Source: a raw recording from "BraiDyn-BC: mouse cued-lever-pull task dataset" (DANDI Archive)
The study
The collection links wide-field calcium imaging of the mouse dorsal cortex to behaviour while water-restricted, head-fixed mice learn over 15 sessions to pull a lever after a tone for water. The same mice were also imaged at rest and, after training, under anaesthesia during sensory stimulation.

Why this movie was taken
It is one of the sensory-stimulation recordings, not picked for its content, so it may be uneventful. Male mouse VG1-GC#78 (VGluT1-Cre::Ai162, 219 days old) expresses GCaMP6s in excitatory neurons, imaged through the intact skull; the signal is population activity, not single cells. Left panel: blue-excited fluorescence, fixed contrast. Right panel: blue minus violet dF/F, which reduces blood-flow signals (some remain on vessels), against each pixel's 25th percentile in this clip, from -1.0% (black) to +23.3% (white). Olfactory bulbs at top, visual cortex at bottom, left hemisphere on the left. Stimuli: flashing light to the left eye 3.8-4.8 and 32.0-33.0 s; white noise 12.8-13.8 and 41.3-42.3 s; right whisker pad stimulation 21.9-22.9 and 49.6-50.6 s. The clip is a 59.4 s excerpt, 199 frames, each averaging 9 raw frames (about 0.3 s). Motion-corrected by the authors; spatial scale not recorded; no behavioural video.

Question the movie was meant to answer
Does activity across the dorsal cortex change around each stimulus, and if so where, on which side and for how long?

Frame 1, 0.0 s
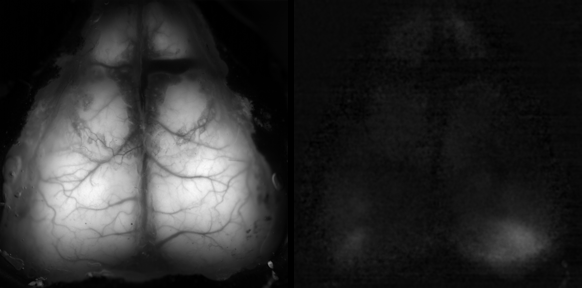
Excitatory neurons across both hemispheres of this anaesthetised mouse carry GCaMP6s, which brightens as calcium enters during firing, so each patch of dF/F reports the summed activity of many cell bodies and their processes, mostly in the upper layers. Through the intact skull the preparation spans the olfactory bulbs, the frontal motor areas, the somatosensory cortex and the visual cortex at the back, with surface vessels and the midline sinus absorbing light over the tissue. Sensory pathways reach these areas through the thalamus and largely cross: left-eye light should favour right visual cortex, and right-whisker stimulation the left barrel cortex. Auditory cortex lies far lateral, so noise may be harder to catch. GCaMP6s decays over about a second or more, so signals will outlast the spikes.

No stimulus is on yet, and most of the cortex sits near its own low baseline. The exception is posterior: right lateral visual cortex is moderately active, with a smaller, weaker patch at the matching place on the left. This is probably spontaneous activity, which under anaesthesia often arises as bilateral slow events, though a leftover from before the clip cannot be excluded. The olfactory bulbs are only faintly raised. Any light response must therefore be judged against a visual cortex that is already fluctuating.

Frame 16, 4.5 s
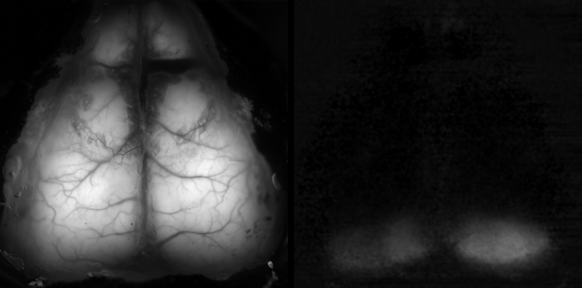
The visual cortex is now responding to the flashing light, and the right side, opposite the stimulated left eye, leads. The earlier right posterior activity faded over about 3 s and was almost gone by 3.6 s, so the response rises from a quiet baseline. That fade fits a spontaneous event ending, with slow GCaMP6s decay prolonging it. At 4.2 s, about 0.4 s after light onset, excitatory neurons across a broad oval of right visual cortex are already up by about 4%, extending further medially than the earlier patch, while the left has hardly moved. By 4.5 s the right reaches 7–8% and the left has joined, at up to about 4% and strongest medially.

The crossed retina–thalamus–cortex route explains the right-sided lead and bias. A left response that follows about 0.3 s later fits relay across the callosum or through medial visual areas, or weak uncrossed input; stray light reaching the right eye should have raised the left at about the same time, unless it was much dimmer. Frontal and somatosensory cortex do not join in; their slight darkening could be reduced activity or a small correction error. Stray flash light in the camera would not normally be confined to visual cortex.

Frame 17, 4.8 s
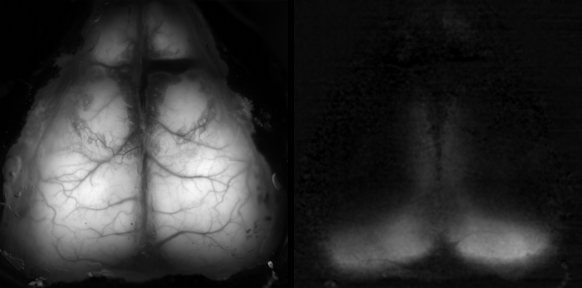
The visual response is still growing near the end of the flash, and it now recruits the medial cortex. Excitatory neurons in both visual cortices are more active than 0.3 s ago. The left has gained enough to fill a similar oval out to its lateral edge, though the right stays stronger. This weakens the idea of a mainly medial left response: the lateral part was simply later or slower to rise.

New, weaker activity forms a strip on each side of the midline, continuous with the visual cortex and running forward through retrosplenial cortex toward medial frontal cortex. Visual areas are known to connect with retrosplenial and cingulate cortex, so the flash is probably spreading through that network; a slow wave triggered by the flash, or shared thalamic input, could do the same. The strips flank the dark sinus rather than lying on it, which favours neurons over blood flow. Lateral somatosensory cortex remains quiet, so this is not a global rise.

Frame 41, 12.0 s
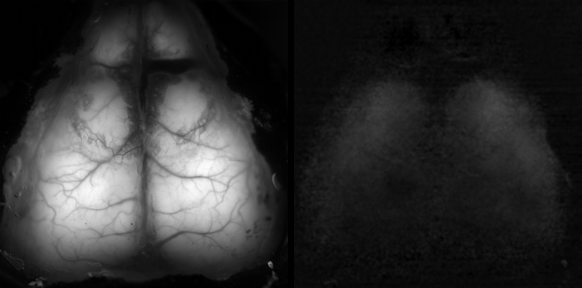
The flash response has peaked and died away, and a separate, spontaneous event has begun in the front of the cortex. Both visual cortices and the midline strips keep gaining until 5.1 s, just after light-off, when the right reaches about 13% and the left 7–10%, and then weaken together. At 6.0 s, as visual cortex falls, paired patches of medial parietal cortex rise within one frame, by about 2.7% on the right and 1.7% on the left. A rise cannot be GCaMP6s decay, so these neurons fire anew, probably driven late from visual and retrosplenial areas. Right lateral visual cortex lasts longest, still faint in the corrected signal at 9.6 s. Its uncorrected fluorescence is back near baseline by about 8.4 s, so firing and GCaMP6s decay probably account for about 3.5 s after light-off and the later trace is mostly blood-flow residue.

The cortex is still at baseline at 11.7 s. At 12.0 s, excitatory neurons in frontal motor and lateral somatosensory cortex of both hemispheres become weakly active (3–4%), slightly more on the right, while visual and midline cortex stay low. This comes about 7 s after the light and 0.8 s before the noise, so neither stimulus readily explains it. Its smooth, bilateral shape, not following vessels, fits a spontaneous slow event under anaesthesia; an unseen movement remains possible. The noise will therefore arrive on an already active cortex.

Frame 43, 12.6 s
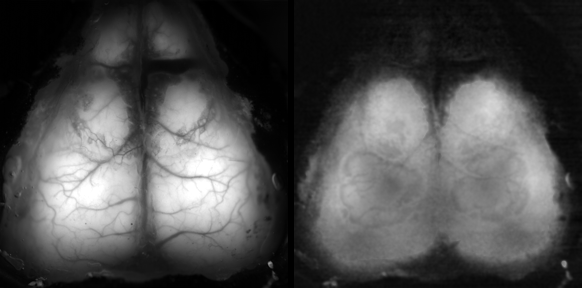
Excitatory neurons across almost the whole dorsal cortex have fired together, so the faint frontal and lateral activity at 12.0 s was the leading edge of a much larger event rather than a local one. By 12.3 s both hemispheres had risen, including the previously quiet visual and midline cortex, and by 12.6 s the signal was higher everywhere. Frontal motor cortex and the lateral margins lead and remain strongest, while central somatosensory cortex and a patch in each visual cortex lag, suggesting a front-to-back, lateral-to-medial spread too fast to follow fully at this frame rate.

The noise starts at 12.8 s, so it cannot have triggered this rise. A spontaneous up state or burst is likely: under anaesthesia, recurrent cortical and thalamocortical excitation often recruits both hemispheres. Arousal or movement remains possible. The olfactory bulbs barely change, which argues against a lamp flicker; the fine vessel outlines are probably residual blood absorption. Any auditory response must now be separated from this event.

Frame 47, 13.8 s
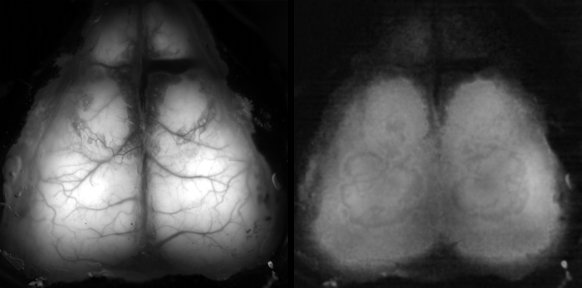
The cortex-wide burst peaks and then collapses, while right lateral cortex stands out as the strongest and longest-lasting site. Excitatory neurons keep gaining activity through 12.9 to 13.2 s. The lagging somatosensory and visual patches largely fill in as the frontal lead fades, supporting the front-to-back, lateral-to-medial spread. By 13.5 s both hemispheres are falling together, and by 13.8 s posterior midline cortex is among the dimmest areas. This near-synchronous decline suits a population switching into a down state, with GCaMP6s decay smoothing the fall.

The right lateral focus saturates the display at 12.9–13.2 s, just after noise onset, and remains brightest at 13.8 s; the left margin rises less. It lies near where auditory and neighbouring temporal cortex should be, so noise may have added to the burst. However, this margin was already rising before the sound, and activity falls while the noise continues. An auditory response is therefore possible but unproven; the second noise is a better test.

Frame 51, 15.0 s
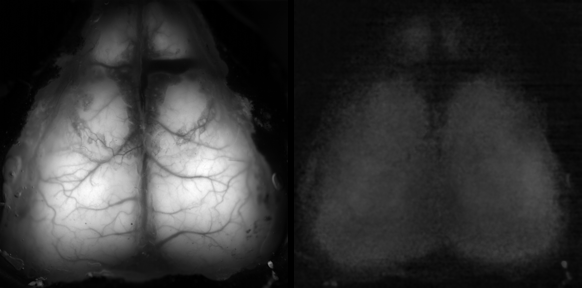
Excitatory neurons across both hemispheres have largely fallen silent together, and what remains is mostly calcium clearing from cells and GCaMP6s releasing it. From 13.8 to 15.0 s the cortical signal drops smoothly to roughly a third of its level, halving in about 0.6–0.8 s, with no new wave or rebound. That speed is plausible for GCaMP6s with little continued firing, supporting the proposed down state. Posterior midline cortex stays dimmest.

The noise ended at 13.8 s, and no offset response appears in lateral cortex. The right lateral focus fades in proportion with its surroundings, staying about 1.5 times the left at both 13.8 and 15.0 s, so its apparent persistence at 13.8 s probably reflects a higher peak rather than prolonged firing. Its link to sound remains unproven.

The olfactory bulbs, which rose by only about 1–3% during the burst, hold that level while the cortex dims. Their small signal is present in the uncorrected fluorescence too, so it is not just a blood-flow residue; bulb activity tied to breathing is one possible source.

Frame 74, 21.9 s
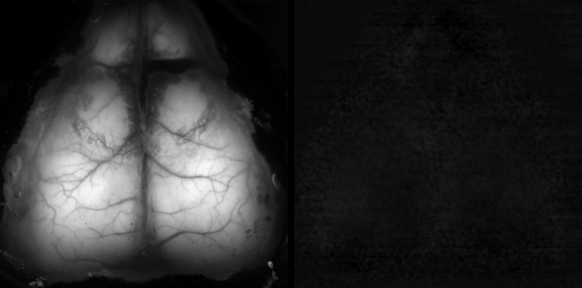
The cortex settles into a quiet state, and excitatory neurons then give the first faint sign of a whisker response, from a low baseline unlike that of the first noise. The burst's calcium signal keeps falling, is weak by 16.2 s and is mostly gone by 17.4–18.6 s, with no second burst. Neurons are probably firing sparsely, as expected of a prolonged down state.

Right lateral cortex appears to recover last, with a faint band at 17.4 s and a trace at 18.6 s. The uncorrected fluorescence there is already near baseline by about 17 s, so this remainder comes mainly from the blood-flow correction, as delayed vessel dilation after the burst would produce, rather than from prolonged local firing.

Posterior visual cortex dips slightly at 20.7 s, again without a fall in the uncorrected signal, so it is probably not reduced firing. The left olfactory bulb brightens weakly near the midline at 19.5–20.7 s while cortex stays quiet, supporting a bulb signal independent of the burst.

At 21.9 s, as whisker stimulation starts, the cortex rises by about 0.7% on average, well beyond the quiet frame-to-frame changes, and most in left posterolateral cortex, near the expected barrel area (about 1.3%), and along the medial frontal midline. This is probably the leading edge of a crossed sensory response, though it is still very small.

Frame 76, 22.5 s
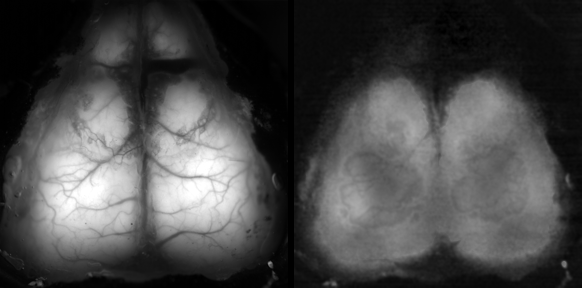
Excitatory neurons across both hemispheres have left the quiet state together, within about 0.6 s of right-whisker stimulation starting. From the trace at 21.9 s, the whole dorsal cortex is active at 22.2 s and much stronger at 22.5 s. The strongest posterior focus is in left lateral cortex, which stays ahead of its counterpart on the right at every step (about 14% against 11% at 22.5 s). It lies roughly where barrel cortex should be, opposite the stimulated whiskers, so crossed thalamic input is a likely source.

Medial frontal cortex gains as fast as the barrel area on both sides, and visual cortex rises in step with them, without the frontal lead of the burst before the noise. Barrel cortex is known to drive whisker motor cortex, but bilateral recruitment this broad looks more like a whisker-triggered up state, perhaps aided by arousal. Central somatosensory cortex lags in both hemispheres, as in the earlier burst, so the same recurrent network is probably engaged. Averaging over 0.3 s limits how far the barrel lead can be timed. A coincidental spontaneous burst remains possible; the second whisker stimulus will test this.

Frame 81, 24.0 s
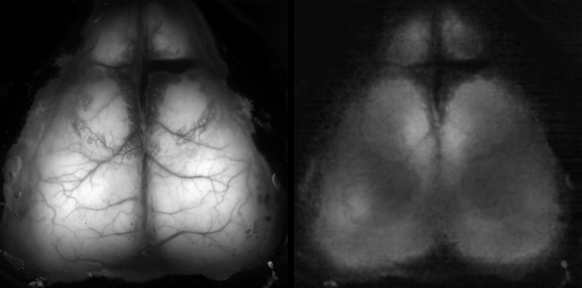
The response has resolved into a left barrel focus and a pair of medial frontal foci as the cortex-wide burst collapses. The left focus peaks at 22.8–23.1 s, around whisker-stimulus offset, at about 20% against 14% at the matching place on the right; its compactness strengthens the case for crossed thalamic drive to barrel cortex. Medial frontal neurons keep gaining until about 23.1 s, while central somatosensory cortex is already dimming, and remain most active at 24.0 s. Barrel cortex is known to excite whisker motor cortex, and callosal or cingulate circuits could probably make this bilateral, though arousal remains possible.

Central somatosensory cortex never fills in, so what I called a lag is better read as weak recruitment; this differs from the pre-noise burst. Most of the cortex falls steadily after 23.1 s, consistent with a down state plus GCaMP6s decay.

Both olfactory bulbs brighten from 22.8 s, within 1 s of whisker onset and while the cortex is still near its peak, reaching 6–7% by 24.0 s. The burst before the noise raised them by no more than about 3%, so the whisker stimulus, through altered breathing or nasal airflow, or feedback from cortex, may be involved. The uncorrected fluorescence rises equally, which argues against delayed blood flow.

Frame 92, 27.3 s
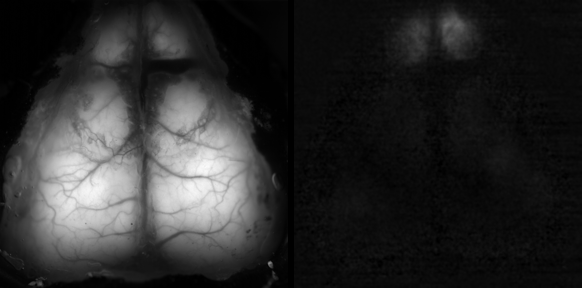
The cortical response to the whiskers has run its course: excitatory neurons across both hemispheres fall quiet together, and by 27.3 s, about 4.4 s after stimulus offset, the cortex is almost at baseline. Most of the drop comes before 25.2 s. The left barrel and medial frontal foci fade in place, without spreading or rebounding, and leave only traces at 26.1–26.7 s. This fits little continued firing plus GCaMP6s decay, with a down state probably following the burst.

A faint oblique band, about 1%, remains in right frontal-to-lateral somatosensory cortex, opposite the hemisphere expected to receive the whisker input. It is present in the uncorrected fluorescence as well, unlike the right-sided residue after the noise-period burst, so weak local activity is possible, but a sensory response is unlikely.

The olfactory bulbs follow their own course, brightening to about 7% at 25.2–25.8 s and staying active at 27.3 s, with the right now stronger. Cortical decay cannot explain this, and because the uncorrected signal carries the whole change, a vascular origin is unlikely. Mitral and tufted cells driven by breathing are plausible; in anaesthetised mice, bulb output neurons are known to lock to the sniff rhythm without odour (PMC7378796).

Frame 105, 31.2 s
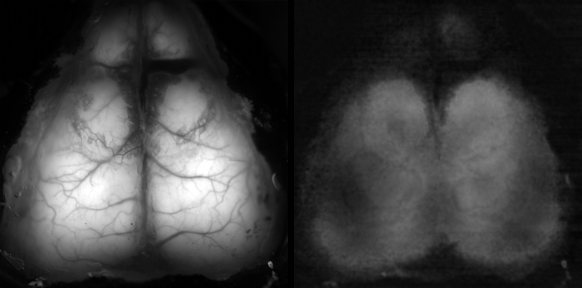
Excitatory neurons have launched another cortex-wide burst, 2 s before the second flash, so light cannot be its cause. After near silence until 29.4 s, frontal motor and adjoining lateral cortex stir weakly on both sides at 30.0 s. They are strongly active by 30.6 s while visual cortex is still dark, and by 31.2 s the signal spans both hemispheres, with the frontal lead already weaker. This front-to-back travel is clearer than before the noise and fits a spontaneous slow wave, with recurrent excitation recruiting tissue ahead while frontal neurons reduce firing. Unseen arousal remains possible.

Left posterolateral cortex, around the expected barrel area, is recruited least, with a weaker counterpart on the right. Lingering adaptation after whisker stimulation could contribute, though late arrival is equally possible.

The bulbs fade from about 28.5 s, the right lasting longer, before the cortex fires, which again separates their timing from the cortical wave. The flash will now meet a cortex that is already active or recovering.

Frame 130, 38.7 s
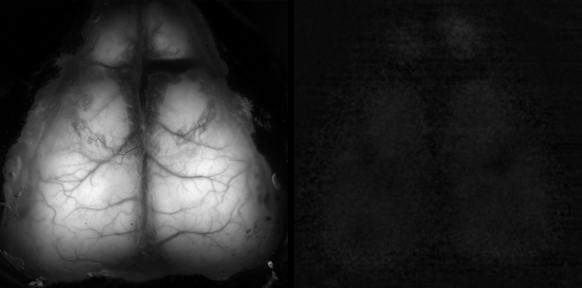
The second flash drives right visual cortex, opposite the stimulated eye, through the down-going phase of the spontaneous burst. That burst reaches its posterior peak at 31.5 s, after frontal cortex has already faded, while left barrel cortex never rises above about 2%, so it was skipped rather than late. At 32.4 s, about 0.4 s after light onset, right visual neurons reverse the fall and form a focus of about 7%; by 33.6 s, after light-off, it stands nearly alone. The left only keeps fading and no midline strip follows. Stray light should recur at each flash, so the first flash's left response now looks more like state-dependent network spread, although a suppressed, recovering cortex could also hide weak input.

From 34.2 s, 1.2 s after light-off, another burst starts in frontal cortex, which leads while most of the cortex stays near baseline, spans both hemispheres by 34.8 s and peaks at 35.1 s. The first flash had no such early follower, and the frontal start repeats the previous spontaneous burst, so a slow wave is likelier than a delayed visual response, though light could have hastened it. The burst fades across both hemispheres by 37.5 s and is near baseline at 38.7 s. The bulbs change by only about 1–2% throughout, so a strong cortical burst need not be followed by bulb brightening.

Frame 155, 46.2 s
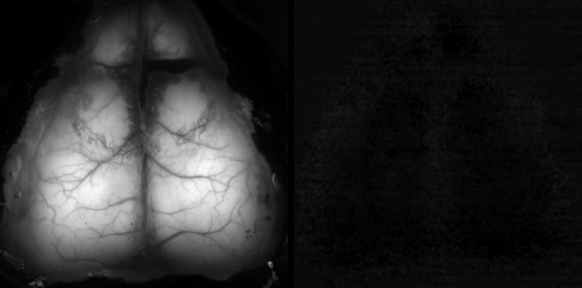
Excitatory neurons along the midline and the back of both hemispheres become briefly and weakly active during the second noise (41.3–42.3 s), this time from a quiet cortex. At 41.1 s the cortex is near baseline. At 41.7 s, about 0.4 s after noise onset, the first activity lies in paired medial parietal patches, the same sites that fired late after the first flash, with fainter posterolateral spots. At 42.0–42.3 s it peaks at about 4%, slightly more on the left, across medial frontal, retrosplenial and medial parietal cortex and the posterior visual margin, curving to posterolateral ends on both sides. It is already fading by 42.6 s and almost gone by 43.8 s, as expected for a short burst followed by GCaMP6s decay.

The timing allows a sound-evoked response, probably reaching these association areas through auditory, thalamic or arousal pathways, but a small spontaneous event is possible. In deeply isoflurane-anaesthetised mice, sound is known to evoke bursts even in visual cortex (PMC3504086); the anaesthetic here is not given. The posterolateral ends could include areas near auditory cortex, much of which may lie out of view. No right lateral focus appears, so the one during the first noise more likely belonged to the spontaneous burst.

The right bulb falls below baseline by 42.6 s and stays low, recovering only partly by 46.2 s, with a matching small dip in the uncorrected signal. Altered breathing-linked input could explain this. The cortex is quiet before the next whisker stimulus.

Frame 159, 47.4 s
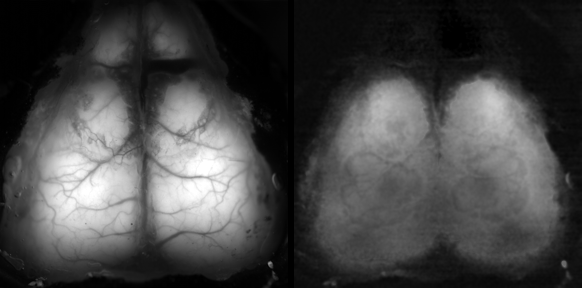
Excitatory neurons have launched another cortex-wide burst, starting about 3 s before the second whisker stimulus and 4 s after the noise ended, so a spontaneous slow wave is again likeliest. This start differs slightly from the earlier frontal lead: at 46.5 s the first faint activity lies in somatosensory cortex on both sides, and by 46.8 s it forms paired bands reaching into lateral frontal cortex while medial and visual cortex stay dark. Frontal neurons then strengthen fastest, and the wave reaches posterior cortex by 47.4 s. The starting site therefore seems to vary between bursts, while strong frontal recruitment and backward, medial spread recur. Near-symmetrical onset suggests callosal or thalamic coupling.

Patches in medial somatosensory–parietal cortex and right visual cortex still lag. The right bulb stays below baseline as cortex fires, so this is not a global brightness change. The whiskers will now probably meet a cortex that is recovering, making this a poorer test than the quiet state at 46.2 s promised.

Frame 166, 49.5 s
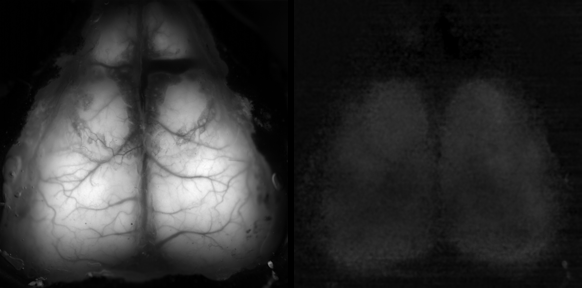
The spontaneous wave completes its run to the back of the cortex and then shuts off across both hemispheres. Frontal neurons peak at about 47.7 s, and they are already weakening at 48.0 s as the posterior visual margins brighten and the lagging right visual patch largely fills in, which supports front-to-back travel. By 48.6 s the signal has dropped steeply everywhere, and by 49.5 s only a dim, even residue remains. Near-synchronous silencing points to a down state, probably through adaptation and inhibition, with GCaMP6s decay smoothing the fall.

The paired medial somatosensory–parietal patches never catch up, so they were weakly recruited rather than lagging; because this burst was spontaneous, weak central recruitment is not a signature of whisker input, as my 24.0 s note might suggest. Right somatosensory cortex again fades slightly late, and the right bulb stays below baseline.

The whiskers, due at 49.6 s, will meet a low but probably refractory cortex, so a weak response would not rule out sensory drive.

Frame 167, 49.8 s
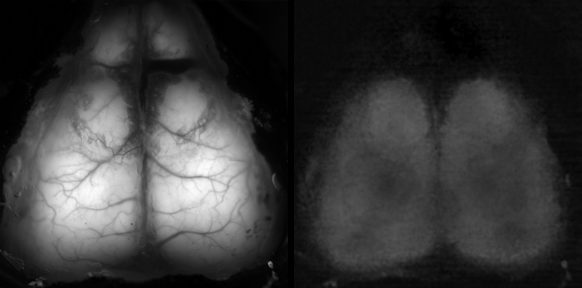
Left barrel cortex leads as excitatory neurons across both hemispheres become active together, only about 0.2 s after right-whisker stimulation begins at 49.6 s. Frontal, lateral, midline and visual cortex all rise within one frame, but the largest gain is in left posterolateral cortex, near the expected barrel area: about 4.5%, against about 2% at the matching place on the right. The fading remains of the previous burst partly hide this in the plain signal. A crossed thalamic input is therefore visible from the first frame of the response.

The two bursts before this began in frontal or somatosensory cortex while visual cortex was still dark, so this start looks more like the first whisker response. A second cortex-wide rise locked to whisker onset, again with the left barrel area ahead, makes coincidence less likely and favours a stimulus-triggered up state, probably carried by widespread thalamic, corticocortical or arousal pathways. Central somatosensory cortex is again weakly recruited, and a right visual patch is also weak. The right bulb stays below baseline, arguing against a lamp change.

My expectation of a refractory cortex was too strong: about 2 s after the last burst's peak, the network can already be re-engaged.

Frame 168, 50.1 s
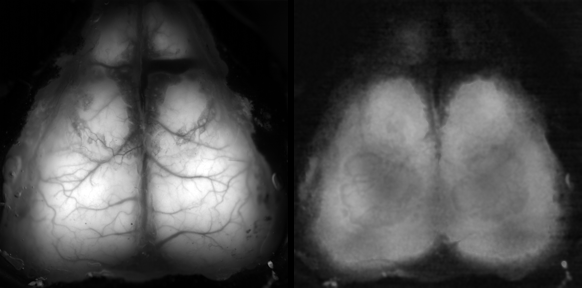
Left barrel cortex stands out as a focus within the growing whisker-locked burst. Excitatory neurons gain strongly across both hemispheres between 49.8 and 50.1 s, but left posterolateral cortex gains most again, reaching about 14% against 10% at the matching place on the right. The same side and place led in the first whisker trial, which makes crossed thalamic drive the likeliest source and shows that the recent spontaneous burst did not abolish sensory input.

The barrel area has now been ahead since the first frame of the response, so it may help ignite the wider burst. Barrel neurons normally fire within tens of milliseconds, however, and 0.3 s averaging with slow GCaMP6s rise cannot exclude a parallel arousal or thalamic route. Medial frontal cortex is strong on both sides, while central somatosensory cortex stays weaker, as before.

Both olfactory bulbs step up by about 2.5% in this frame, about 0.5 s after whisker onset and together with the cortex rather than after it. The first whisker trial raised them similarly early, so the stimulus may change breathing or nasal airflow, although feedback from the cortical burst remains possible.

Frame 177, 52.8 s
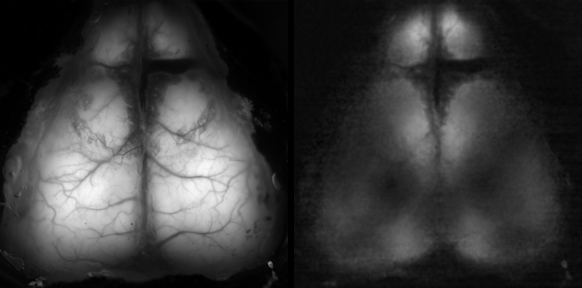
The second whisker response loses its left bias within about a second, then narrows from a cortex-wide burst to midline networks and fades. Excitatory neurons reach peak signal across both hemispheres at about 50.7 s, around stimulus offset at 50.6 s. Left barrel cortex is still the more compact focus, but from 50.4 s right lateral cortex gains as a broader band and saturates the display at 50.7 s; by 51.6 s the two barrel areas are equal, and right lateral cortex outlasts the left. The crossed drive therefore shows mainly in the first second, and the later right-sided activity is probably network recruitment, perhaps through the callosum. Both lateral areas have collapsed to under 8% by 52.2 s.

Medial frontal cortex outlasts them. At 51.9 s these neurons brighten slightly again, together with paired medial posterior patches, probably medial visual or retrosplenial cortex. A rise cannot be GCaMP6s decay, so this is probably a brief second firing phase in a midline association network, resembling the pattern after the second noise; arousal could drive both. Central somatosensory cortex falls lowest.

Both bulbs climb steadily from the early stimulus period to about 14% at 52.8 s, still rising as the cortex falls. The uncorrected fluorescence rises as much, so breathing-linked input is likelier than slow blood flow.

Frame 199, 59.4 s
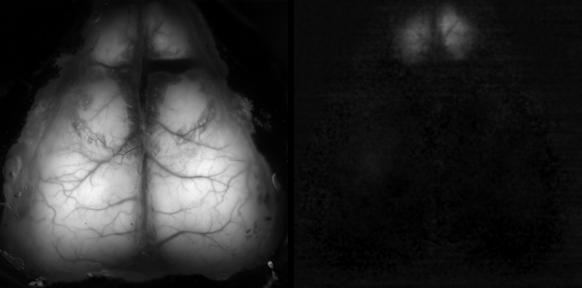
Excitatory neurons across both hemispheres finish the second whisker response and fall quiet, with no full burst following. Medial frontal and paired posterior foci fade in place: they are faint by 54.0 s and nearly gone by 56.1 s. This fits GCaMP6s decay after the brief second firing phase, followed by a down state. At 58.2–58.5 s frontal and lateral cortex brightens by about 1% on both sides, in the region where earlier spontaneous bursts began, then subsides by 59.4 s. It is probably a spontaneous event that failed to recruit the network.

Both bulbs keep rising to a peak of about 14–17% near 54.3 s, as strong as many cortical bursts, stay high until about 56.1 s, and have roughly halved by 59.4 s, when the right is slightly stronger. Outlasting the cortex points to separate bulb drive, perhaps breathing-linked. Slow blood flow is unlikely, because the uncorrected fluorescence carries the same rise.

Overall, whisker and light trials repeat a contralateral sensory lead, within variable network bursts lasting seconds, while an auditory response remains unproven.

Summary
Excitatory neurons across the dorsal cortex of this anaesthetised mouse alternate between quiet and bilateral bursts lasting a few seconds, on which sensory pathways impose local, mostly crossed responses. Recurrent cortical and thalamocortical excitation probably drives the bursts; near-synchronous shutdown suggests down states, smoothed by GCaMP6s decay. Spontaneous bursts began before the first noise (12.0–13.2 s), before the second flash (30.0–31.5 s), soon after that flash (34.2–35.1 s, though light may have hastened it) and before the second whisker trial (46.5–48.0 s). They generally recruited frontal cortex early and strongly and spread backward.

Light drove right visual cortex first (4.2 s), then both sides and the midline (4.5–5.1 s); the second flash drove the right alone (32.4–33.6 s). Whisker stimulation was twice followed by a cortex-wide rise in which the left barrel area gained most at or near onset (21.9–23.1 and 49.8–50.7 s), with medial frontal activity lasting longer. Noise was followed only by weak midline and posterior activity, peaking at 42.0–42.3 s. The olfactory bulbs kept separate timing: they rose during both whisker responses and remained raised over nearly silent cortex at 27.3 and 59.4 s.

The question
The movie answers this partly. For whiskers, activity changes in both trials: bilateral cortex rises within about 0.3 s, left barrel cortex is the sided focus (21.9–24.0 s, but only 49.8–50.7 s in the second trial, after which right lateral cortex matches it), and most signal is gone within about 2–4 s of offset, medial frontal cortex lasting longest. For light, right visual cortex responds both times about 0.4 s after onset (4.2, 32.4 s); the first response then involves left visual, midline and medial parietal cortex and lasts about 3.5 s after light-off, fainter later signal being mostly blood-flow residue, while the second is cut into by spontaneous bursts. For noise, the first trial is confounded by a burst already under way (12.6–13.8 s), and the weak bilateral response at 41.7–42.6 s, though well timed, is unproven. Two trials per stimulus, slow GCaMP6s and 0.3 s averaging limit timing and certainty.

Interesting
1. Whisker stimulation was twice followed by a cortex-wide burst, once from quiet and once about 2 s after a spontaneous burst, whereas the first flash stayed largely posterior. Because the left barrel area gained most at or near onset both times, whisker input may itself trigger up states, or act through arousal. Confidence is moderate, given two trials. Test by delivering many stimuli at different phases of the slow rhythm, with sham trials and EEG.

2. The olfactory bulbs brightened within 1 s of both whisker stimuli (22.8, 50.1 s), reached about 7% and 14–17%, and outlasted the cortex (27.3, 59.4 s), yet changed by no more than about 3% around the strong spontaneous bursts at 12.9, 35.1 and 47.7 s. The uncorrected fluorescence rose equally, so blood flow is an unlikely cause; whisker-evoked changes in breathing or nasal airflow, or arousal, are candidates. The timing is fairly certain, the cause is not. Test by recording respiration and bulb electrodes and blocking one nostril.

3. Paired medial somatosensory–parietal patches stayed weak in several bursts (22.5, 47.4, 50.7 s), but at nearly the same places neurons fired selectively late after the first flash (6.0 s) and first during the second noise (41.7 s), and they filled in during the first burst (13.2 s). They can therefore respond, so poor expression or optics is unlikely to explain their silence; different inputs or local inhibition may decide their recruitment. Confidence is moderate. Test with laminar recordings, atlas registration and varied anaesthetic depth.

